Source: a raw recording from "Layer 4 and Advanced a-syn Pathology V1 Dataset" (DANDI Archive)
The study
Alpha-synuclein preformed fibrils, which seed Lewy-like aggregates, were injected into mouse primary visual cortex (V1). Neuronal calcium was then imaged in vivo: layer 4 at 3-6 months after injection, and another mouse line at an advanced stage of pathology.

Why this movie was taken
It is one of many runs collected to follow V1 activity, not chosen for what it shows. It is a spontaneous activity run, with no stimulus listed, in live Scnn1a-Cre:GCaMP8s mouse 1086, 4 months after injection; whether this mouse got fibrils or was a control is not stated. Two-photon imaging of GCaMP8s, mainly in layer 4 excitatory neurons; it brightens when they fire and does not label aggregates. Left: fluorescence, fixed contrast. Right: same field, dF/F against each pixel's 30th percentile in this clip, black 0% to white +84%; fine speckle is noise and embossed edges are tissue motion. Imaged at 10 Hz; four raw frames averaged per movie frame (0.4 s), 150 frames, 0 to 59.6 s, cut from a 3000-frame run (raw frames 449-1048). Resized, smoothed and rigidly aligned (shifts up to 4 px); bleaching not corrected. Brief events are blurred by averaging. Scale not recorded; the picture may be rotated or mirrored.

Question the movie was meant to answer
Without a listed stimulus, which cells in this field change in brightness, when, and are any changes isolated or shared between cells?

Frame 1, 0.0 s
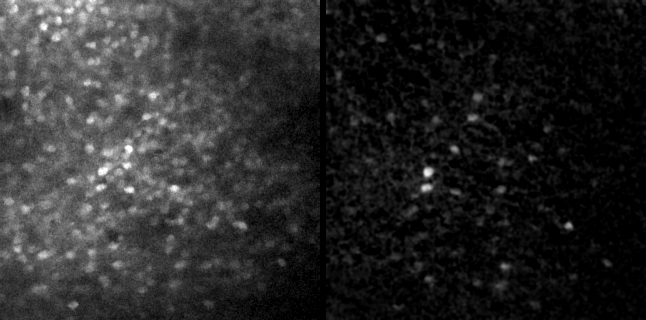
This is a network of mainly layer 4 excitatory neurons in the visual cortex of a live mouse, each small bright body being a soma that expresses GCaMP8s. In V1 generally, these cells receive thalamic input and excite one another and the layers above, while inhibitory neurons, unlabelled here, limit how many fire. Spikes open voltage-gated calcium channels; calcium binds GCaMP8s and brightens it, then pumps and buffers clear the calcium and the cell dims. With no listed stimulus, the run probes ongoing drive from thalamus, recurrent circuits and behavioural state. Seeded alpha-synuclein could alter that drive, but aggregates are unlabelled and this mouse's treatment is unknown.

At the start the network is sparsely active. Many somata are visible in fluorescence, yet only a few stand clearly above their own baseline: two neighbouring cells most strongly, one distant cell, and a scattering of weaker ones. Resting brightness also depends on indicator expression and depth, so a bright soma need not be firing. The neighbouring pair is elevated together, which could reflect shared input or coincidence; because their rises came before the clip, their order is unknown. Most of the population is near baseline, so no field-wide event is under way.

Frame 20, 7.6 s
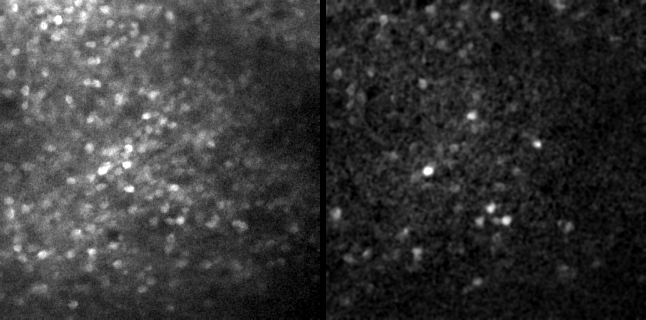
The network keeps passing activity among small, changing sets of neurons, then swings from a lull to renewed firing. The initial pair dims by 1.2 s, consistent with calcium clearance after firing. Other cells then take over: one far from the pair brightens around 2.4 s and fades, and another, weakly raised at the start, peaks near 4.0 s. By 6.4 s most somata are near baseline.

At 7.6 s several cells stand out together: one member of the original pair, the cell active at 4.0 s, a solitary distant cell and a tight group of three neighbours. The pair's other member stays dim, so their early co-activation was not obligatory. The group probably shares thalamic or recurrent input, although averaging hides its firing order. A diffuse rise accompanies these cells; it may be neuropil activity, but axial tissue motion could also contribute. Most somata still lack strong transients, so recruitment is shared but selective.

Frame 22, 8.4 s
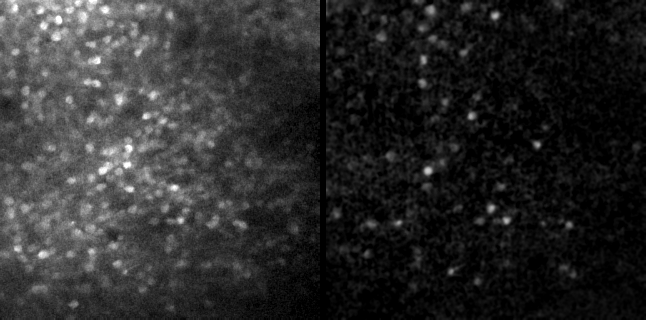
The cells recruited at 7.6 s are now recovering together, as expected when firing slows and calcium is pumped out and buffered. The strongest cell, from the original pair, stays bright at 8.0 s and is clearly dimmer by 8.4 s; the group of three and the solitary distant cell also fade. The indicator itself is quick: in fly visual neurons jGCaMP8s halves in about 0.2 s [PMC10060165]. Cells that keep well over half their rise after 0.8 s therefore probably still fire some late spikes, on top of residual calcium. The diffuse rise falls alongside the somata, by about a third at 8.0 s and two thirds at 8.4 s. That fits neuropil input tapering over about a second. The tissue holds still laterally through these steps, so movement is a weaker explanation, although a small axial shift is not excluded.

Meanwhile, a few other cells rise weakly by 8.4 s: two near each other beyond the original pair, and scattered single cells elsewhere. Activity is therefore turning over among small subsets rather than spreading outward from the earlier group. Some of these faint newcomers, including one with a thin tail, may reflect tissue movement into focus.

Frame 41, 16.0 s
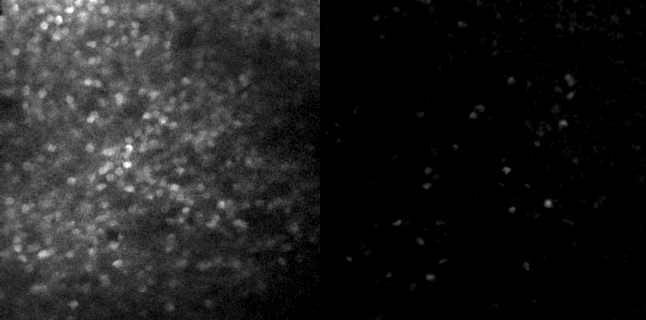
The network continues to hand activity between individual neurons with staggered, overlapping transients. One central cell, already raised at 8.4 s, climbs in uneven steps to a peak near 10.8 s, is still bright at 12.0 s, then fades to a low level by 13.6 s and sinks further. Repeated partial rises on the way up suggest several rounds of spiking rather than one burst. A distant cell appears near 12.0 s, peaks at 12.4 s and stays strong through 14.8 s, probably from repeated spikes, with few other cells rising at its onset. The immediate neighbour of the brightest cell at 8.4 s peaks at 13.6 s, while that brighter cell has faded. Even adjacent neurons are therefore not locked together. Several scattered cells join around 12.0 to 13.6 s, perhaps through brief common drive.

By 16.0 s these cells are dimmer and the background has dropped, consistent with less neuropil and somatic activity. However, the tissue starts to move sideways between 14.8 and 16.0 s after staying still since about 6 s, so a focus change could explain part of the drop and the faint cells newly visible at 16.0 s. The background dip at 9.6 s comes without lateral movement, so quieter neuropil is more likely there.

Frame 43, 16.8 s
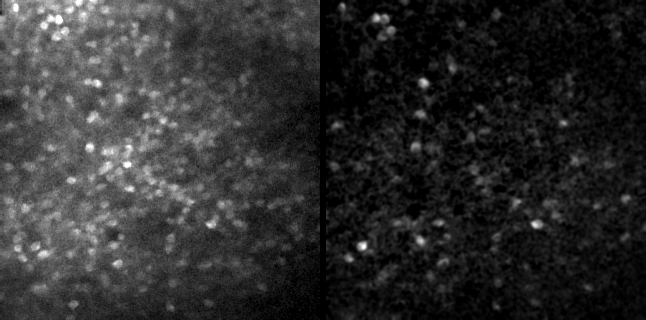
The network moves abruptly from a quiet spell into its broadest co-activation since the burst at 7.6 s. At 16.4 s the population is still near baseline, with one central neuron and a few others only faintly raised. By 16.8 s a tight cluster of about four neighbours and single cells far apart brighten together, some strongly. Rises that sharp in separated somata suggest near-synchronous spiking, probably from shared thalamic, recurrent or arousal-related drive; averaging hides who fired first within the 0.4 s step.

The surrounding neuropil also rises, while some soma-sized patches stay dark, as expected if many axons and dendrites are active around silent cells. The tissue had already moved by a pixel or two over the preceding two seconds, but it does not jump sideways at this step, so the sudden rise is not a simple shift. Several cells faintly visible at 16.0 s fade as the new set appears, which fits the idea that those faint cells reflected focus, and a slightly altered focal plane could still colour the diffuse rise. The brightest somata are harder to explain by movement.

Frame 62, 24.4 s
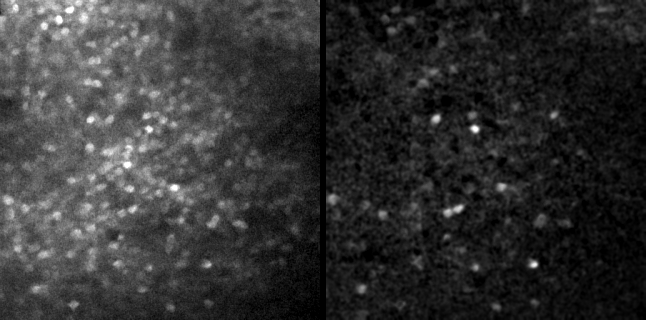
The shared burst crests just after 16.8 s, then gives way to several seconds of staggered firing in small local groups. By 17.2 to 17.6 s more neurons have joined, including distant single cells, and the neuropil is at its highest so far. One late cell climbs from near baseline to very bright within about a second, and another passes the display limit by 18.0 s, so recruitment lasted longer than one common volley. Most other participants fade from 18.0 s, but one of the tight cluster stays bright, probably through continued spiking. At 19.2 s several close neighbours of the brightest cell rise as it dims, and a cell in another group flares strongly, only to be much dimmer by 20.8 s, as expected for a burst followed by calcium clearance. The tissue moves sideways by a few pixels between 17.6 and 20.4 s, so weak and diffuse changes then are uncertain; movement could also accompany the drive behind the burst, though behaviour is not shown.

A central cell, modestly raised from 20.8 s, steps up at 22.8 s and is very bright by 23.2 s while its neighbour fades. In a touching pair, one member brightens before the other joins by 24.4 s. Local recurrent input could produce such sequences, as could separate drive. One cell remains raised from 19.2 to 24.4 s, probably through repeated spiking. The diffuse rise at 20.8 s covers only part of the field, so regional neuropil activity or uneven tissue movement could explain it.

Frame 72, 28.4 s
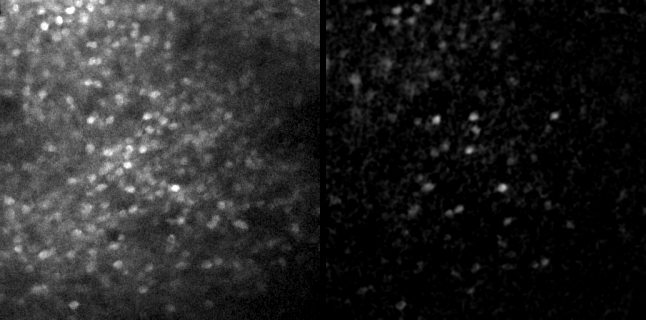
The network keeps working through small, overlapping groups of cells, with one modest shared rise at 25.6 s but no large burst. The central cell that peaked between 23.2 and 24.4 s is clearly dimmer by 25.2 s and stays low, as expected when spiking stops and calcium is cleared. Its neighbour becomes the brighter of the two by 27.2 s, reversing their earlier order. Local competition through inhibition could do this, but so could independent inputs.

At 25.6 s several scattered cells brighten in one step, with the neuropil and without lateral movement, so a weak common input is likely; most of them fade within about a second. The touching pair stays raised together through 27.6 s, though one member leads at 25.2 to 25.6 s, before both fade by 28.4 s. Another central cell dims at 25.2 s, then is strong again from 26.4 to 27.6 s, which implies renewed spiking. A separate distant cell is brightest near 26.0 to 26.4 s and stays raised to 28.0 s.

By 28.4 s the diffuse signal has dropped across most of the field but persists in one region. Neuropil activity may have become regional, although uneven axial motion could also explain this and some of the joint dimming.

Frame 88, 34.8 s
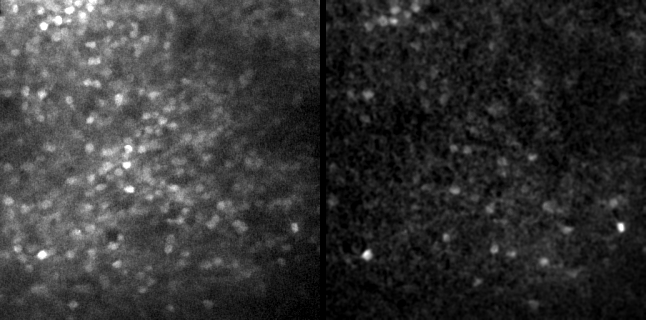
The network lets its earlier activity lapse, re-engages a few cells together at 30.0 s, then runs down into its quietest stretch of this interval before two far-apart neurons lead a new rise. The scattered cells raised at 28.4 s are mostly weak by 29.6 s, and the close pair has sunk to a low level. At 30.0 s both members of the pair and a separate neuron brighten in the same step along with the neuropil and without lateral movement, which suggests a small shared input. The pair stays raised until about 31.6 s and is nearly dark by 32.8 s. The separate neuron holds a plateau until 32.4 s and is gone by 33.2 s. One burst would fade sooner with this indicator, so it probably kept spiking. One central neuron dips at 29.6 s, is strong again from 30.4 to 32.0 s, so it probably fired again, and fades by 33.6 s.

Both distant neurons are faintly raised at 32.8 s and strong by 34.8 s. Their roughly parallel climb suggests continued spiking, perhaps under shared drive, though coincidence is possible. At 34.8 s a local group of neighbours and much of the neuropil also rise modestly. Axial movement could contribute to that diffuse rise, but hardly to the two strong cells, which began brightening earlier.

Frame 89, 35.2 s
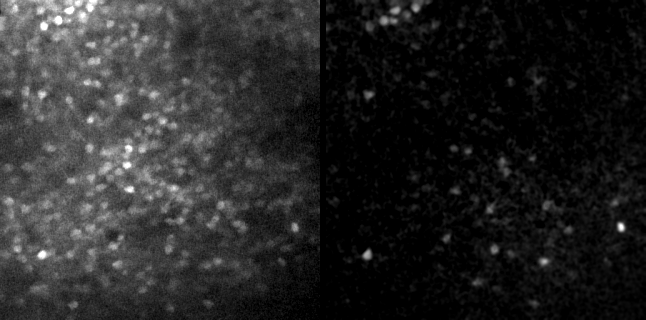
The diffuse signal collapses within one 0.4 s step, while the active somata largely keep their calcium, so the broadening at 34.8 s does not grow into a population burst. The two distant neurons remain the strongest: one is somewhat dimmer, perhaps beginning to recover, and the other is still bright, probably from continued spiking or slow calcium clearance. The local group of neighbours also stays raised, with a few members slightly brighter despite the falling background, which supports real firing in that group.

Elsewhere, several weakly raised cells dim along with their surroundings, whereas one of two adjacent central cells stands out more clearly, probably from new spikes. The background falls furthest around the quiet cells and persists in one region. Neuropil input could have stopped unevenly, since GCaMP8s can dim within a few hundred milliseconds, but a tilted or axial tissue shift would give the same pattern and could account for some of the weaker somatic dimming.

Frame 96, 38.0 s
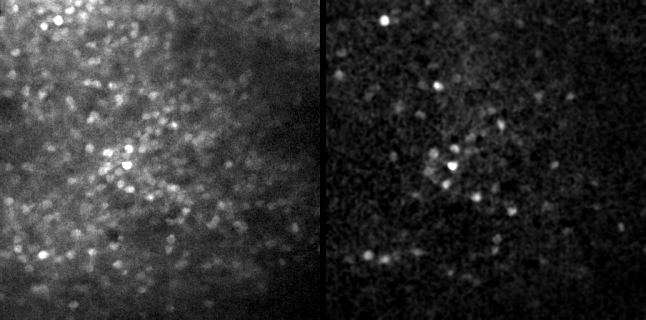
The network drops to a sparse state, then recruits a central group of neurons into a new shared burst. The two distant cells separate: one decays steadily after 35.6 s, as expected when spiking stops, while the other dims, brightens again by 36.0 s and stays strong through 36.8 s. The latter probably fired again, so its dip at 35.2 s was not lasting recovery. In the local group, one neuron takes over and stays bright to 38.0 s as its neighbours fade.

The central burst builds in steps. Its brightest cell is faint at 36.8 s and climbs from 37.2 s; a few neighbours and the neuropil join by 37.6 s, and several nearby somata rise sharply at 38.0 s with scattered distant cells. This fits shared input amplified by local recurrent excitation, though early brightening does not prove that one cell recruited the rest. Axial movement could add to the diffuse rise, but poorly explains such strong, selective somatic increases.

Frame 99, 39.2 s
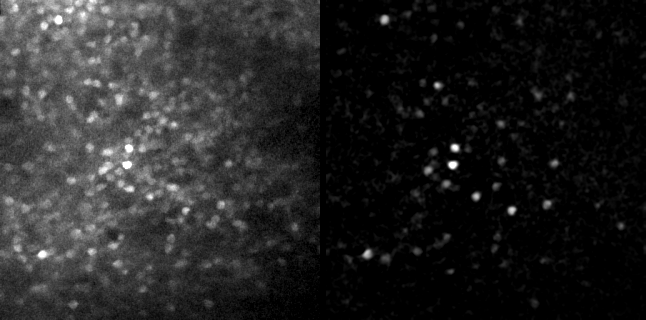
The central burst crests and then begins to wane, leaving a few strongly active neurons. By 38.4 s the brightest cell's close neighbour has climbed sharply to join it, another cell in the cluster has brightened, and two neurons just beyond the cluster have strengthened. This stepwise recruitment over about a second fits shared input sustained by recurrent excitation, though separate inputs with different timing would look similar. The neuropil peaks with them, but distorted cell outlines at 38.4 s point to tissue movement, so part of that rise is suspect.

Most participants hold through 38.8 s. By 39.2 s the diffuse signal has collapsed and many somata are dimmer, while the two central neighbours remain strong, probably from larger or later spike bursts. An axial shift could exaggerate this abrupt drop. Against it, one distant cell brightens and another, beyond the cluster, becomes clearer, so both probably fired late as the shared drive faded.

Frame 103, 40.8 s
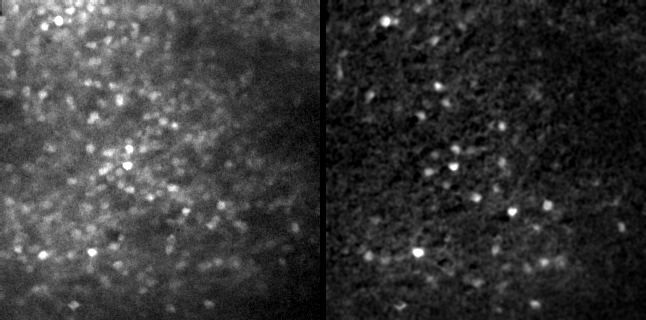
The central burst finishes running down, and the network then begins a new episode in which a different, distant neuron becomes brightest while several cells from the burst fire again. Through 40.0 s most participants dim and the neuropil falls to a low, consistent with drive ending and calcium being cleared. The two central neighbours separate: one fades early, while the other stays brighter longer, probably because it fired more or later spikes.

The distant neuron is only faint through 40.0 s, rises sharply at 40.4 s and reaches the display limit by 40.8 s, so it probably fired a strong burst. It does not rise alone: in the same 0.4 s step a dozen or so cells brighten, including the central neurons and the two just beyond the cluster. About half of the strongest participants of the 38.4 s burst are strong again in this episode, which points to renewed common or recurrent drive, not to one neuron recruiting the rest. A nearby neuron, already active at 39.2 s, instead dims by 40.8 s. The diffuse rise begins mainly on the distant neuron's side of the field at 40.4 s, then spreads field-wide. Embossed edges at 40.8 s show tissue movement, which makes the weaker gains there uncertain, but the joint rise at 40.4 s precedes it.

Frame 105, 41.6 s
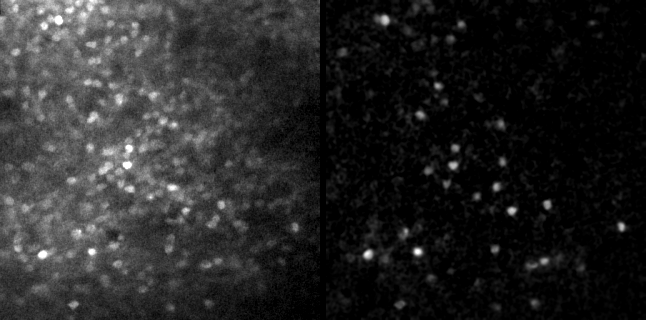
The episode narrows to fewer, separately timed neurons as its shared component fades. The leading neuron stays near the display limit through 41.2 s and dims slightly by 41.6 s, so its strongest firing has probably passed. A nearby neuron that was weak at 40.8 s becomes strong by 41.6 s, and a small cell between the two emerges. Both gain while their surroundings darken, which supports new spiking, whether driven by the leader, by common input or independently.

A central neuron flares at 41.2 s and is already dimmer by 41.6 s, as a short burst would do, while a far-off solitary neuron rises from 40.8 s, is strong by 41.2 s and holds. That solitary neuron and the one near the leader are the same two distant cells that climbed together at 34.8 s and then separated, so they are active together again, perhaps through an input they share. Several other central cells decline from 40.8 s, consistent with calcium clearance. The diffuse signal falls in two steps to near baseline, as if neuropil input stopped, but the tissue was moving at 40.8 s, so settling could explain part of this drop and the weaker dimming.

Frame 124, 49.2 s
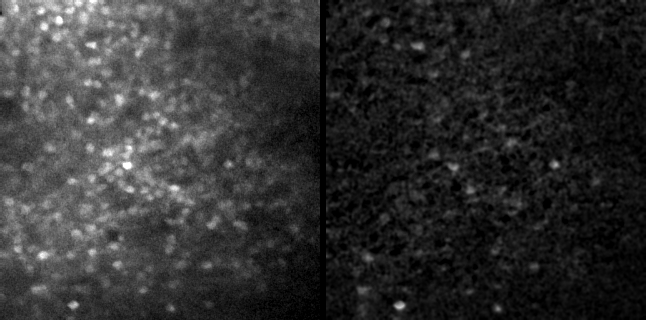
The network hands activity to a new set of neurons, converges on a scattered co-activation, then runs down. Most cells active at 41.6 s have dimmed by 44.0 s as calcium clears, while two well-separated neurons, only weakly raised before, become very bright. At 45.6 s a central neuron peaks, a far-off cell that had faded is strong again, and several somata in another group stand out, even though the diffuse signal has dropped. That supports selective spiking, probably from common or recurrent input, rather than a field-wide focus change.

By 46.8 s most participants are dim, but one distant neuron has rebrightened, implying renewed firing. The first of the two bright neurons stays raised to 49.2 s, probably through repeated spikes.

At 49.2 s a diffuse, mesh-like rise fills the field without strong new somatic recruitment, leaving soma-sized dark gaps. Incoming neuropil activity around silent cells could do this, but tissue movement is equally plausible.

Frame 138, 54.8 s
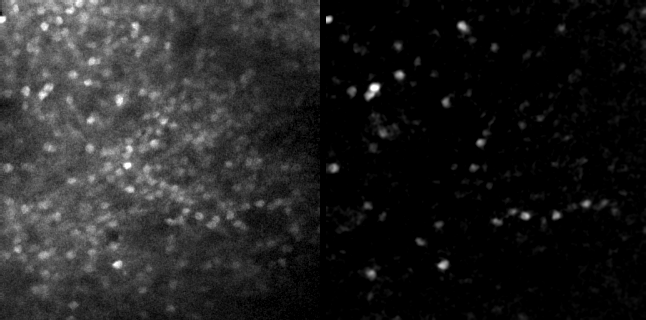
The network falls nearly silent, then builds a new shared episode in steps, while the tissue moves and settles at a different focal depth. At 50.0 s the diffuse signal has collapsed and one neuron brightens, fading by 51.2 s. This comes with the most abrupt change of the whole image so far, so its isolation is uncertain. The field then shifts by up to a few pixels from 50.4 s and the plane keeps changing. Many resting somata gain or lose clarity even without transients, which active firing alone would not do. Two separate neurons rise in steps from 50.4 s and, with a close neighbour of one and a distant cell near the other, are strong by 52.8 s. At 53.6 s about twenty cells brighten in one step, and by 54.0 s a row of neurons, scattered single cells and the neuropil are raised, probably through common drive plus recurrent excitation.

By 54.8 s the neuropil has dropped sharply and two early participants are much dimmer after decaying over about a second, as calcium clearance would allow. One strong neuron's touching neighbour brightens, as does a distant cell, supporting late spiking. The row's members rose at different times, which favours individual firing, but their outlines also become clearer in fluorescence, so tissue moving into focus probably explains some weaker, sustained gains.

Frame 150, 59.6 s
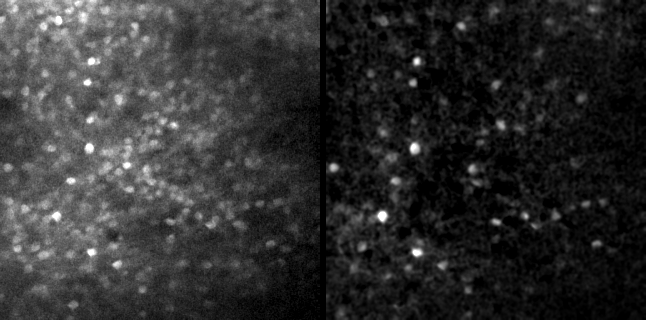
The network moves from the tail of the last episode into the most widespread shared burst of the clip, then hands activity to other cells as the clip ends. The touching pair fades gradually after 55.6 s. In the row, two members become strong by 56.4 to 56.8 s, one of them more than doubling, while most others weaken, so at least these two probably spiked individually.

The burst starts at 56.8 s, when about twenty scattered neurons brighten in one step, and it builds to a crest at 58.0 s, when two close neighbours, a distant neuron and many weaker cells are raised with the neuropil, as expected from shared drive. Roughly a third of a hundred cells are clearly active then, still a minority. The tissue stays at the altered focus it reached earlier, which may make some weaker cells look raised, but it does not lurch during the burst, so the step at 56.8 s is probably real. By 58.8 s the diffuse signal has fallen back, yet the strongest somata stay bright, consistent with slower calcium clearance or continued spiking.

From 59.2 s those cells dim while three separated neurons become the brightest, one already rising at 58.8 s. The neuropil rises again modestly at 59.6 s without lateral movement. An arousal change could lie behind both burst and movement, but running affects V1 excitatory cells little in darkness [PMC5030095], and neither lighting nor behaviour is recorded here.

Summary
Layer 4 excitatory neurons are driven by thalamic input and by one another, with inhibition limiting how many fire. Spikes admit calcium, which brightens GCaMP8s until pumps and buffers clear it. Here the network alternated between lulls and selective recruitment. Two neighbours dominated at 0.0 s, several cells rose together at 7.2 to 7.6 s, and staggered single-cell transients followed to 16.0 s. At 16.8 s a tight cluster and distant cells brightened within one 0.4 s step, and the burst crested at 17.2 to 17.6 s. Overlapping local activity filled 18 to 34 s, with small shared rises at 25.6 and 30.0 s. A central burst built stepwise from 37.2 s, crested near 38.4 s and waned by 39.2 s; at 40.4 s many of its cells fired again while a distant neuron became brightest. Scattered co-activation came at 45.6 s and near silence around 50.0 s. The tissue then moved to a different focal depth and stayed there, with shared episodes from 53.6 s and from 56.8 s, the latter cresting at 58.0 s. At 59.6 s separated neurons were again strongly active. Most visible somata stayed near baseline even in the broadest episodes.

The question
Partly answered. Spontaneous changes occurred in scattered single neurons, neighbouring groups and widely separated cells, both alone and together. Relatively isolated rises include the distant cell at 12.0 s and the central cell at 22.8 to 24.0 s. Shared changes are clearest at 7.6, 16.8 to 17.6, 38.0 to 38.4, 40.4 to 41.2, 53.6 to 54.0 and 56.8 to 58.0 s. Each involved a minority: about 13 to 21 of some 250 responsive cells in most, and 34 at 58.0 s. Sharing was loose: the initial pair separated at 7.6 s, and the two distant neurons that climbed together at 34.8 s diverged, then were both strong again at 41.6 s. Strong, compact somatic rises are convincing. Weak cells and diffuse changes are less so near 15 to 20 s and 40.8 s, when the tissue moved, and after 50 s, when the focal plane had changed. Counts and cell identities before and after 50 s are therefore not directly comparable. Averaging hides firing order within 0.4 s. The movie cannot link activity to alpha-synuclein.

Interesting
1. Some neurons recur. The brightest cell at 40.8 s is strong again at 45.6 and 59.6 s, and 7 of 13 strong cells at 38.4 s return at 40.8 s, whereas the 17.2 s burst shares none with the 38.4 s one. This could mean a few highly excitable cells, a drive that briefly repeats, or flexible ensembles. Moderately sure of the recurrence, unsure of the cause. Test: track cells across all 3000 frames, excluding periods out of focus, and compare co-activation with time-shuffled traces.

2. Diffuse signal can collapse while somata stay bright, as at 35.2 s, but it can also fade in step with them, as at 8.0 to 8.4 s. Neuropil input may end sooner than somatic firing, or the focus may have shifted. Low certainty. Test: extract somatic and neuropil traces at 10 Hz, alongside a calcium-insensitive reference dye and pupil or running records.

3. Tissue movement around 15 to 20 s and 49 to 56 s accompanies two of the periods with broad bursts. The animal may have moved or changed arousal as the network fired, or movement may have exaggerated the bursts; other bursts, such as 7.6 s, came with the tissue still. Moderately sure of the overlap, unsure of the cause. Test: relate image shift to burst times over the whole run, with running and pupil records.

